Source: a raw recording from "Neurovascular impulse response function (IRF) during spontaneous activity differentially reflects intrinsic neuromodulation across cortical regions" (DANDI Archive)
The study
The authors use widefield imaging of dorsal cortex in awake, head-fixed mice to ask whether the coupling between spontaneous neuronal activity and haemodynamics depends on neuromodulation. Pupil, whisking and body movement track arousal; other recordings include a mutant control sensor or noradrenergic receptor blockade.

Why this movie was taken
It is one of many resting-state recordings, not chosen for what it shows. Female Thy1-jRGECO1a mouse Thy1_302, implanted cannula, window over one hemisphere, anterior up (picture may be rotated or mirrored). No stimulus. Same field in three panels: left, neuronal calcium (jRGECO1a); middle, norepinephrine (GRAB-NE); right, total haemoglobin (blood volume). Brighter is more, relative to each pixel's clip median, so steady levels are invisible. Excerpt of 54 s, 181 frames, about 0.3 s apart; in the middle and right panels alternate frames are interpolated. Ranges: calcium -5.3 to +7.1% dF/F, GRAB -3.0 to +3.3% dF/F, haemoglobin -2.2 to +2.1 uM. Pupil 13-18% of eye diameter (2 s means; recording median 16). Images are smoothed and masked; single cells are not resolved. Fluorescence is corrected for haemoglobin absorption, but vessel artefacts can remain; no motion or bleaching correction was added. Spatial scale not recorded.

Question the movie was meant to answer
How do spontaneous calcium, norepinephrine and blood-volume signals vary over time and across the cortex, and how are they related?

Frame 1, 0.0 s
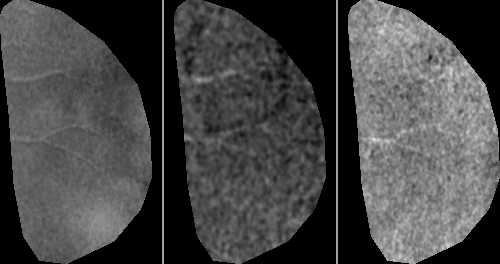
Dorsal cortex in this awake, resting mouse combines excitatory neurons, noradrenergic axons and a surface-to-capillary vascular network. Thy1-driven jRGECO1a reports summed calcium, and so roughly the spiking and synaptic activity, of mainly pyramidal neurons. GRAB-NE reports extracellular norepinephrine, which comes from locus coeruleus axons branching widely through cortex and rises with arousal. Total haemoglobin reports blood volume. In other work, local activity dilates arterioles within about a second or two, whereas norepinephrine can constrict vessels directly and also alter neuronal firing. The recording asks whether spontaneous activity predicts blood volume in a fixed way or whether that link shifts with norepinephrine.

At the start, cortical calcium is near or slightly below its clip median, apart from a modestly more active posterior-lateral patch, probably within visual or neighbouring association cortex. Norepinephrine is below its median across nearly the whole hemisphere, while blood volume is around or slightly above its own, without a focus matching the calcium patch. This suggests a quiet, low-noradrenergic moment, though one frame cannot reveal lags or coupling. Branching surface vessels, apparently running laterally from the midline, stand out in all three signals; in the two fluorescence signals they probably reflect residual haemoglobin absorption or movement rather than neuronal activity or transmitter release.

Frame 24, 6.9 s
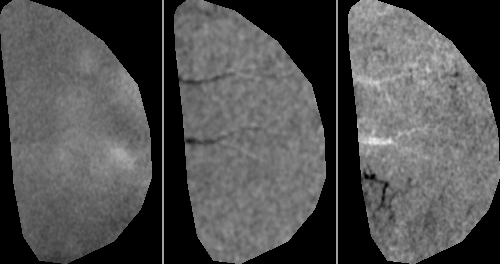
The cortex leaves a low-norepinephrine state as the mouse's arousal rises slightly. Apart from one brief rise at 0.6 s, GRAB-NE stays below its median until 3.6 s, then is near it from 4.2 s. The recorded body movement and pupil are larger from about 4 s than at the start, so locus coeruleus axons were probably recruited; in other work these axons follow movement bouts and precede pupil dilation (PMC10238096, PMC5105162). Calcium is faster and more regional: pyramidal populations activate centrally near 2.4 s, across central and posterior cortex at 4.2 to 4.5 s, lapse by 5.1 s, recover broadly at 5.4 s, and then fire mainly in lateral and posterior-lateral foci, probably somatosensory or neighbouring cortex. The broad rise accompanies the norepinephrine rise, but this sampling cannot say which leads.

Blood volume does not simply follow calcium. It rises everywhere to about 1 uM above its median at 1.8 s, while calcium is low, then falls back and stays near its median from 4.2 s, through the broad activation. Low norepinephrine relaxing vessels early could contribute, but one episode cannot establish it. Branching vessel deficits appear anterolaterally, vanish within about a second, then appear posteromedially, so movement is as plausible as constriction. Surface vessels in GRAB-NE repeatedly flip sign, supporting the earlier artefact reading.

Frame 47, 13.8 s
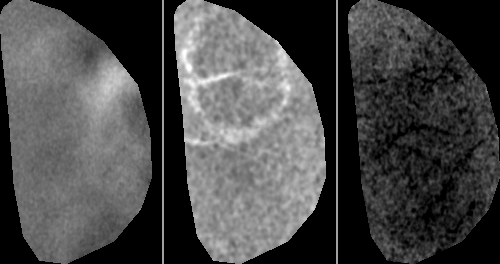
Pyramidal activity swings widely while its regional focus moves. Calcium is broadly raised at 8.1 s, collapses for a single frame at 9.3 s, deepest in frontal and central cortex, and is back slightly above its median by 9.6 s. That could be a synchronous pause in firing, as in the down states described in other work, but a drop and recovery within about 0.6 s could also be artefact; norepinephrine and blood volume were not sampled at that instant, so they cannot decide. Lateral foci come and go until a posterior-lateral one at 10.2 s. Activity then becomes broad at 11.4 s, strongest in medial-central cortex, subsides by 12.3 s, and by 13.8 s an anterolateral population is active instead.

Blood volume dips by about 1 uM at 8.4 and 11.4 s and further at 13.8 s, refilling between the dips, and GRAB-NE is raised at each dip. Noradrenergic constriction would give this pairing, but vessels rarely constrict and refill so fast, and the ring in GRAB-NE, matching no cortical boundary, points to movement or imperfect haemoglobin correction. The broad activation at 11.4 s coincides with a blood-volume dip, so local dilation does not explain these hemisphere-wide swings.

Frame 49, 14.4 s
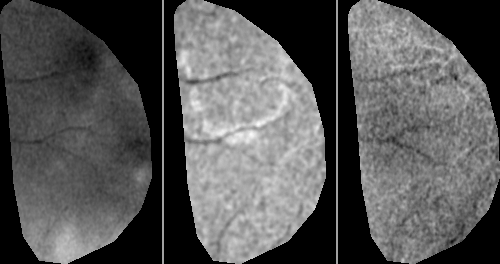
Cortical activity shifts from front to back within about half a second. The anterolateral pyramidal population largely quiets by 14.1 s, leaving a weak remnant just medial to it. By 14.4 s calcium is below its median across frontal and much of central cortex, while a posterior population, probably visual or neighbouring association cortex, becomes active along with a small lateral focus. The posterior patch appears without a visible wave crossing the cortex between, so separate networks probably alternate. The frontal fall is shallower than the collapse at 9.3 s and may be another brief withdrawal of firing, but vessel outlines emerging with it suggest that movement contributes.

Blood volume rebounds from well below to near its median across the hemisphere, too fast and uniform for vessel refilling alone. GRAB-NE stays raised, so the opposing pairing seen at 13.8 s breaks here, weakening both a fixed noradrenergic constriction and a simple correction error as its explanation. The persisting ring and sign-flipping vessels still look artefactual.

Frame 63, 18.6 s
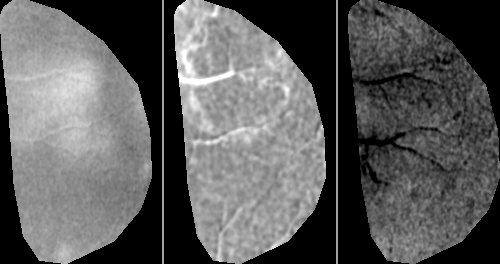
Pyramidal activity builds from posterior cortex into a broad bout as the mouse begins to whisk and move more. The posterior population fires through 15.6 s, lapses at 15.9 s while a small frontal-central focus appears, then returns at its strongest from 16.5 to 17.4 s, probably in visual cortex, as central cortex recovers too. By 18.0 s anterolateral and lateral foci remain, and at 18.6 s a broad anterior-central population, probably sensorimotor, is active. Whisking and body movement are above their recording medians from 16 s. Movement-related drive therefore probably explains much of this rise, as fidgeting drives ongoing activity in other work (PMC8802326).

Blood volume is only slightly raised in the posterior activation, then falls about 0.9 uM below its median by 18.6 s; any response to the latest focus may not have had time to develop.

GRAB-NE plunges as blood volume rises at 15.0 s and is high as it falls at 18.6 s, but it rebounds at 15.6 s with blood still raised, so the opposing pairing is not fixed. Swings this fast probably exceed norepinephrine clearance and sensor unbinding, favouring shared measurement error, though the slower upward trend by 18.6 s could be real release. Posteromedial vessel deficits develop from about 16.8 s and persist, so some constriction is possible, but the abrupt deficit across the central vessel trees, with GRAB-NE's ring returning, still suggests movement.

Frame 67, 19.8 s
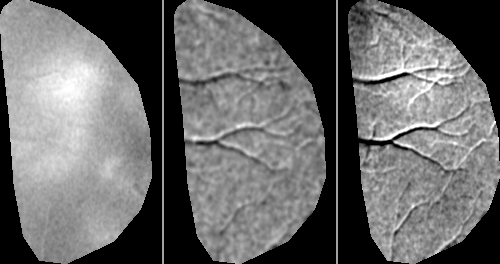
Pyramidal networks in the anterior-central cortex, probably sensorimotor, stay active while other populations briefly join them. Calcium sharpens into an anterior-to-central band at 18.9 s, and posterior cortex falls below its median by 19.2 s. By 19.5 s activity is broad and strongest in a medial-central focus; this fades by 19.8 s, leaving the anterior-central focus and a small posterior-lateral one. Recorded body movement is at its strongest so far in these seconds, so motor or sensory drive from fidgeting probably sustains the bout.

Blood volume recovers to near its median by 19.2 s and is above it across anterior and central cortex by 19.8 s, most in the active anterior-central territory, as activity-driven dilation would predict. But vessels then carry excess haemoglobin along their anterior edges and a deficit along their posterior edges, the pattern expected if the cortex shifts forward, which suits a moving mouse. The posteromedial branch deficits also largely disappear, weakening the earlier constriction reading.

GRAB-NE is high at 19.2 s and eases by 19.8 s but stays above its median. Norepinephrine has now been raised for over a second, alongside movement and cortical activation, so some real release is likely, although vessel edges in GRAB-NE show that movement and imperfect correction contribute.

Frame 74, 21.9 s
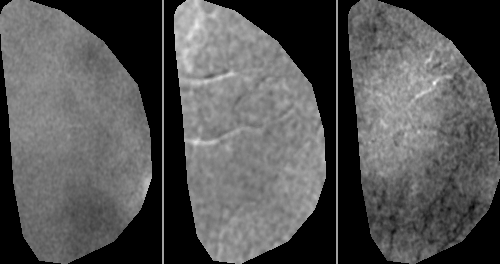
Pyramidal cells in anterior-central and medial-central cortex fire a strong, synchronous burst, and local blood volume follows. Calcium exceeds the display range across both territories at 20.1 s and across a smaller area at 20.4 s, then declines; it is still raised there at 21.0 s and close to its median by 21.9 s. A brief posterior-lateral focus appears at 21.3 s.

By 21.0 s blood volume is raised across roughly the same territory, about 1 uM more than the hemisphere average in anterior-central cortex, with thin, winding branches standing out, probably dilating arterioles. The surplus outlasts the burst and eases by 21.9 s as frontal and posterior cortex fall below their medians. The overlap and roughly one-second lag are the clearest sign so far of activity-driven dilation. Unlike the paired vessel edges at 19.8 s, these branches are raised along their length. One was already raised then, so dilation probably began during the earlier activity.

Norepinephrine stays above its median throughout, modestly higher after the burst and most in medial frontal cortex. Sustained release during an active bout is the simplest reading, and it could favour constriction outside the active territory, but GRAB-NE's persistent vessel outlines keep that tentative.

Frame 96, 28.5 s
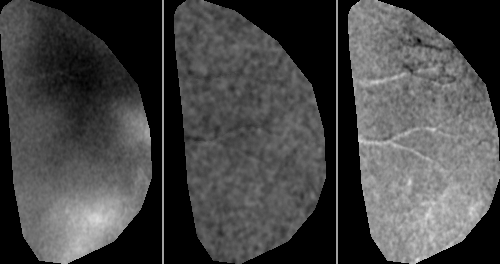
Pyramidal populations activate in turn, blood volume follows some of them locally, and norepinephrine outlasts the preceding bout before subsiding. A lateral focus, probably somatosensory, peaks near 23.1 s. Blood volume is relatively spared there as it falls elsewhere, and stays so at 24.0 s after calcium has subsided, consistent with delayed local dilation. Anterolateral and posterior foci alternate from 24.9 s. By 28.5 s, frontal-central calcium is deeply reduced while posterior cortex, probably visual, is strongly active. Posterior branches hold extra blood from about 28.2 s, probably a response to activity there since 27.6 s; frontal branches show deficits.

GRAB-NE stays high from 22 to 24 s although whisking and movement have fallen and calcium is near its median, then declines, with interruptions, to well below its median by 28.2 s. Release during the 18 to 21 s bout that clears over several seconds would fit this slow course.

A faster hemisphere-wide component is superimposed. Blood volume reaches its low at 23.4 s, before GRAB-NE peaks at 24.0 s with refilling already under way, so that norepinephrine peak cannot have started the fall. By 25.2 s blood is above its median and GRAB-NE near it. The abrupt changes, the ring and opposite-signed medial trunks (possibly veins) keep measurement error likely.

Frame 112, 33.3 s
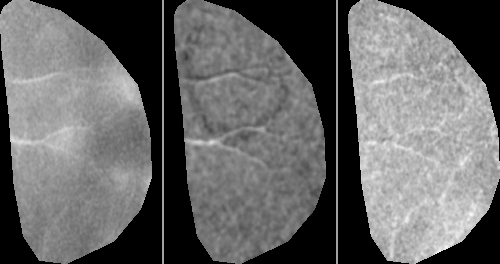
The cortex passes through a low-arousal lull in which pyramidal activity and norepinephrine are low and blood volume is high. Whisking and movement are near their lowest at 28 to 30 s; the posterior, probably visual, population is quiet by 29.4 s, and calcium is below its median across most of the cortex at 30.0 s, lowest anterolaterally. GRAB-NE then averages about 1% below its median from 30 to 32 s, while blood volume climbs to about 1.2 uM above its own at 30.6 s. Noradrenergic withdrawal relaxing vessels would fit, although the fastest part, a jump in GRAB-NE at 29.4 s and collapse by 30.0 s, is probably too fast for clearance.

Posterior tissue behaves locally: it keeps its blood as the rest of the hemisphere dips at 29.4 s, and its branches stand out along their length until 30.9 s. That supports the delayed local dilation proposed at 28.5 s.

Anterolateral and lateral foci return at 31.5 s; by 32.4 s activity is broad but weak, with medial-central and posterior-lateral foci. After a brief relapse, anterolateral and medial-central populations lead at 33.3 s. Blood volume rises again to 33.0 s, before this last activation, so it cannot be a response to it. Paired vessel edges at 32.4 s indicate brain movement.

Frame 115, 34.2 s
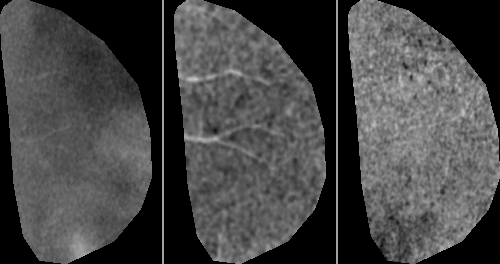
Pyramidal cells in central cortex fire together briefly, then activity withdraws from front and centre as a posterior population switches on. The separate anterolateral and medial-central foci give way at 33.6 s to a band reaching from anterior-lateral into central cortex. By 33.9 s calcium is near its median, except for a deep posterior low and a faint anterolateral remnant. At 34.2 s this pattern inverts: frontal and anterolateral populations are far below their median, lateral cortex is relatively spared, and a small far-posterior focus, probably visual, is active. As at 14.4 s, no wave is seen crossing between them.

Blood volume stays raised through the burst and falls to about its median by 34.2 s, best kept centrally and lowest posteromedially and anterolaterally. Central sparing could be a delayed response to the burst, and the posterior deficit may reflect the preceding lull there, but one second is short. GRAB-NE changes little overall, so a norepinephrine surge is not evident behind the fall; its vanishing ring and sign-flipping anterior trunk again suggest movement.

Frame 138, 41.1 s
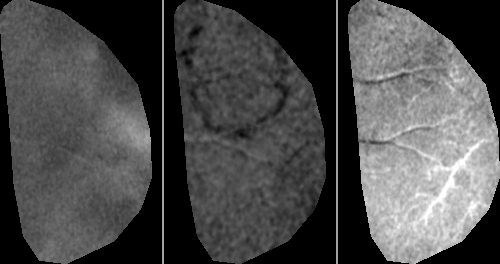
Pyramidal cells in posterior-lateral cortex fire a strong burst, and a nearby arterial tree appears to dilate. After posterior cortex quiets at 35.4 s, activity is weak and shifting: medial-central at 35.7 and 37.8 s, lateral, probably somatosensory, at 37.2 and 38.7 s. By 39.6 s calcium is low almost everywhere, when whisking and pupil are near their lowest. At 39.9 s the posterior-lateral burst is intense while frontal cortex is far below its median; by 41.1 s only a lateral focus remains.

A branch entering laterally, probably from the middle cerebral artery, shows a deficit at 39.0 s, fills by 40.2 s and is strongly raised along its length at 40.8 s, with side branches, near the burst site. Lateral and posterior-lateral tissue already exceeds the rest of the hemisphere at 40.2 s, too soon for the burst alone, so dilation probably began with the 38.7 s activity and was reinforced. The same tree also stood out as blood rose everywhere at 30.6 and 33.0 s, so part of its filling is global.

Blood volume is low from 34.8 to 39.6 s, then rises across the hemisphere. GRAB-NE is slightly raised for much of that low, notably at 37.2 s, when posteromedial branches show a deficit, and plunges about 2% below its median at 40.8 s. Norepinephrine could therefore constrict vessels and then release them, but so sudden a plunge, the ring and edged medial trunks keep measurement error plausible.

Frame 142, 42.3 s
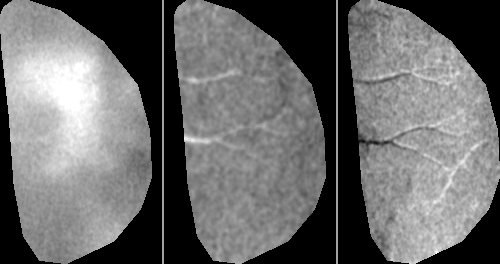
Pyramidal cells in anterior-central cortex, probably sensorimotor, fire one of the clip's strongest bursts as the mouse comes out of a quiet spell. The lateral focus has largely faded by 41.4 s and activity there is only faint at 42.0 s. By 42.3 s calcium exceeds the display range anterior-centrally, with a band reaching back through central cortex, while a medial-central pocket is less active. Recruitment within about 0.3 s suggests synchronous network activation. Recorded whisking and pupil size step up from about 42 s, so an arousal or movement bout probably drives it.

The lateral arterial tree gradually loses its extra blood but remains the most raised structure, fitting dilation that outlasts the posterior-lateral activity. Frontal blood volume falls sharply at 41.4 s and stays low at 42.0 s, before the burst.

GRAB-NE climbs out of its deep low but is still slightly below its median at 42.0 s, so a norepinephrine surge above the median does not visibly precede the burst; an arousal signal recruiting both remains possible. Medial trunks, possibly veins, brighten in GRAB-NE exactly where haemoglobin falls, so imperfect absorption correction probably contributes.

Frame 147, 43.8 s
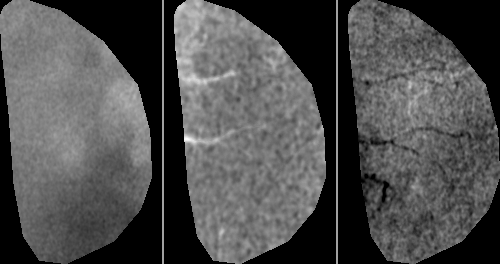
Pyramidal activity spreads back from the anterior-central burst and then decays over about a second, while blood volume persists locally in its wake. At 42.6 s the burst has recruited the previously quieter medial-central cortex and a far-posterior population. By 42.9 s it has more than halved anterior-centrally, but central cortex stays above its median through 43.5 s, when a weak central focus stands out. Anterolateral and lateral cortex, probably somatosensory, leads at 43.8 s as posterior-lateral activity withdraws.

Blood volume rises across the hemisphere at 42.6 s, too soon and too widely to be a response to the burst alone, then falls by 43.2 s. The burst territory is spared and winding branches there hold extra blood through 43.5 s. This lag of about a second repeats the local dilation proposed at 21.9 s. The lateral arterial tree loses its surplus, while posteromedial branch deficits deepen steadily, so real constriction there is plausible.

GRAB-NE rises with blood volume at 42.6 s, falls with it by 43.2 s, then recovers, mainly frontally, by 43.8 s. The usual opposition is therefore absent, and a norepinephrine surge does not explain the blood-volume fall, although it could help sustain it; the returning ring keeps movement plausible.

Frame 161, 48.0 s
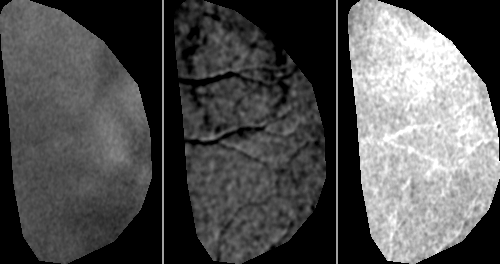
Pyramidal networks turn over quickly during an active bout, then most of the cortex quiets as blood volume reaches one of its highest levels. Calcium is broadly raised at 44.4 to 45.3 s, while recorded movement is strong and the pupil at its largest. It contracts to a frontal-to-lateral band by 45.9 s and gives way to a posterior-central focus at 46.5 s. Anterolateral and lateral foci, probably sensorimotor, lead at 47.4 s; by 48.0 s only a weak lateral one remains.

Blood volume falls from 45.6 s to about 1.1 uM below its median at 46.8 s, then rises to 1.3 uM above it by 48.0 s, most anteriorly and along central and lateral branches, partly overlapping the 47.4 s foci. Local dilation may contribute, but the swing takes only about 1.2 s and covers quiet cortex.

GRAB-NE mirrors it, with a peak of nearly 2% at the 46.8 s trough and a deep low at 48.0 s. On average it is above its median from 44 to 47 s, so norepinephrine released with the movement could have constricted vessels and then withdrawn. This reversal, however, probably outpaces clearance, and the ring, inverting from peak to low, favours shared measurement error. The medial trunks' deficit at 44.4 s reverses by 45.3 s, weakening the posteromedial constriction proposed at 43.8 s.

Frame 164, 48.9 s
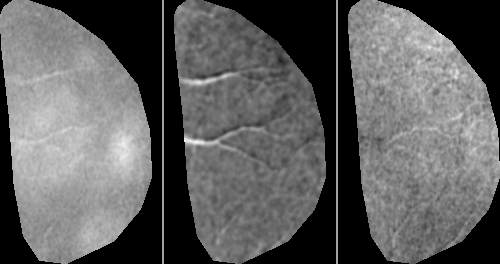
Pyramidal networks leave their lull and re-engage across most of the hemisphere, while blood volume falls from its high. Calcium is still low at 48.3 s apart from a faint anterolateral focus. By 48.6 s it recovers broadly and a small lateral population fires; by 48.9 s this lateral focus, probably somatosensory, is strong, medial-central and posterior populations have joined, and the anterolateral one has faded.

Blood volume returns to about its median by 48.9 s, too soon for a response to this activation. It is best kept anterolaterally and laterally, with a central branch still raised along its length, perhaps outlasting dilation from the 47.4 s activity.

GRAB-NE climbs from its deep low toward its median as calcium recovers. A small arousal shift releasing norepinephrine could both re-engage cortex and constrict vessels. Yet the medial trunks brighten in GRAB-NE, the posterior one where haemoglobin shows a deficit, so imperfect absorption correction or movement remains likely.

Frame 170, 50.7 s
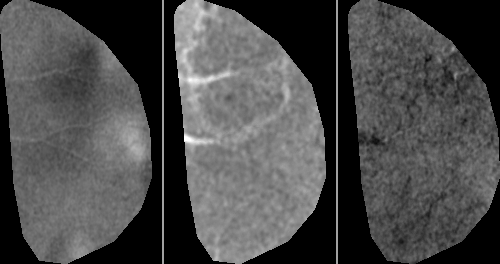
Pyramidal cells in lateral cortex, probably somatosensory, fire repeatedly while frontal populations fall silent. The broad activation shrinks to a posterior-central focus at 49.2 s and is gone by 49.5 s. Lateral cortex then leads, strongly at 49.8 s, and spreads posteriorly at 50.1 s. Anterolateral calcium dips at 50.1 s, falls deeply across frontal cortex at 50.4 s and partly recovers by 50.7 s, probably a regional withdrawal of firing. A renewed lateral focus and a small far-posterior one are then active.

Blood volume rises anterolaterally by 49.8 s, about a second after the broad activation, but posterior cortex, also active then, stays depleted. Local activity alone therefore does not predict the response. By 50.7 s blood volume is low nearly everywhere, only slightly spared laterally.

GRAB-NE reaches its median by 49.5 s, holds through this rise and much of the fall, then increases at 50.7 s. Norepinephrine could deepen the late fall but did not evidently start it; the returning ring again suggests movement or correction error.

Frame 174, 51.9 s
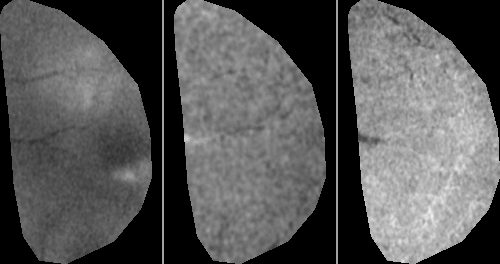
Pyramidal activity withdraws across the hemisphere and re-forms anteriorly, while blood volume refills from the back. The lateral, probably somatosensory, focus shrinks by 51.0 s, and calcium falls below its median almost everywhere at 51.3 s, sparing a weak far-posterior population. Anterior-central cortex recovers from 51.6 s and leads by 51.9 s, beside a deep lateral low and a small posterior-lateral focus, so neighbouring networks are in opposite states.

Blood volume bottoms at 51.0 s, about 1.2 uM below its median. By 51.6 s posterior and posterior-lateral tissue has already refilled while frontal cortex lags, and posterior-lateral branches are raised along their length at 51.9 s. This is one to two seconds after activity spread there, but the local lead is only a few tenths of a micromolar on a hemisphere-wide recovery, so it is weak support for delayed dilation. Frontal vessels remain depleted, perhaps reflecting the earlier frontal silence.

GRAB-NE is high at the blood-volume minimum and just as high as posterior refilling begins at 51.6 s, so norepinephrine withdrawal did not evidently start it. Its later abrupt fall and vanishing ring again suggest measurement error in the global component.

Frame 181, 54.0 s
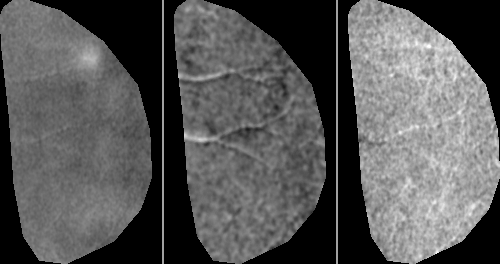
Pyramidal cells across the hemisphere activate together briefly, and blood volume recovers afterwards. The anterior-central focus fades through 52.2 s. Activity builds posteriorly and laterally at 52.5 s and is broad at 52.8 s, strongest in a posterior-lateral focus. It has already subsided by 53.1 s. A lateral low follows, before a compact anterolateral population, probably sensorimotor, fires at 54.0 s.

Posterior-lateral branches hold a large surplus at 52.2 s and lose most of it by 52.8 s despite the renewed activity. Nearly all regions are raised similarly at 52.2 s, so this is mainly the hemisphere-wide swing, too fast for dilation alone, rather than a clear local response to the 50 s activity. Frontal vessels stay depleted until 52.8 s, then refill by 53.4 s, plausibly following the anterior-central activity.

GRAB-NE again opposes blood volume: low at 52.2 s, about its median at 52.8 s, low at 53.4 s. Norepinephrine clearance is unlikely to be this fast, and medial trunks flare at 52.8 s, so shared error probably dominates. Across these seconds local coupling is hard to separate from the global swing, and noradrenergic control of global tone remains unproven.

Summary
In this resting cortex, pyramidal networks fire in brief, shifting patterns grouped into bouts that accompany whisking and body movement, norepinephrine rises with or just after those bouts, and vessels adjust blood volume locally and globally. The main bouts run from about 16 to 21 s and 42 to 45 s; calcium is strongest in anterior-central and medial-central, probably sensorimotor, cortex (20.1 and 42.3 s). Norepinephrine stays raised from about 18 to 24 s, then falls to its lowest sustained level at 30 to 32 s, a quiet spell with little calcium and high blood volume. Between bouts, activity moves among frontal, lateral and posterior populations, often within a second, with an intense posterior-lateral burst at 39.9 s.

Blood volume in a region tends to exceed the hemisphere average about a second after that region's calcium does, as expected if activity dilates nearby arterioles. Over this lies a hemisphere-wide swing every few seconds in which GRAB-NE usually opposes blood volume: norepinephrine high with blood low at 46.8 s, the reverse at 48.0 s. Norepinephrine could set vessel tone, but many reversals are probably too fast for its clearance, so measurement error or movement probably contributes.

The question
Largely for timing, not for cause. Calcium is fast and regional; GRAB-NE is mostly hemisphere-wide; blood volume combines both. After removing the hemisphere mean, local blood volume follows local calcium best at 1.2 s in six of seven regions (r 0.4 to 0.7), most visibly after the bursts at 20.1 and 42.3 s; posterior cortex at 49.8 s is an exception. Averaged over 3 s, norepinephrine follows calcium by 0 to 2 s (r about 0.8), and similarly in two other recordings, one from this mouse; calcium itself tracks whisking, movement and pupil (r about 0.65 in 2 s means). In other work noradrenergic axons behave this way (PMC10238096). Global opposition between GRAB-NE and blood volume (r about -0.5) breaks at 14.4, 15.6 and 42.6 s. A similar but weaker opposition appears with a mutant sensor that cannot respond to norepinephrine, and it is nearly absent in the two other recordings, so it cannot be credited to norepinephrine alone. One clip cannot show whether norepinephrine changes the coupling.

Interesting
1. Frontal populations withdraw while posterior or posterior-lateral ones fire (14.4, 28.5, 39.9 s), without a visible travelling wave, although over the clip frontal and posterior calcium rise and fall together (r about 0.5). Networks may compete briefly, or thalamic input may switch them. Confidence is moderate in these episodes, low in the cause. Test with faster imaging and focal silencing.

2. At 40.8 s the lateral arterial tree is raised along its length, not only near the burst. Dilation may be conducted upstream through endothelium, as shown in other work (PMC12337775). Confidence is low, because the same tree fills in global rises at 30.6 and 52.2 s. Test by measuring arteriole diameter and blocking endothelial coupling.

3. Blood volume swings across the hemisphere every 2 to 4 s. The swings have similar or larger amplitude in three other recordings, but less than half in a noradrenergic blockade recording from this mouse. They may be norepinephrine-dependent vessel tone, or breathing or heartbeat aliased by slow sampling, which blockade could also alter. Confidence is low. Test with full-rate data, respiration and ECG recordings, and repeated blockade sessions.

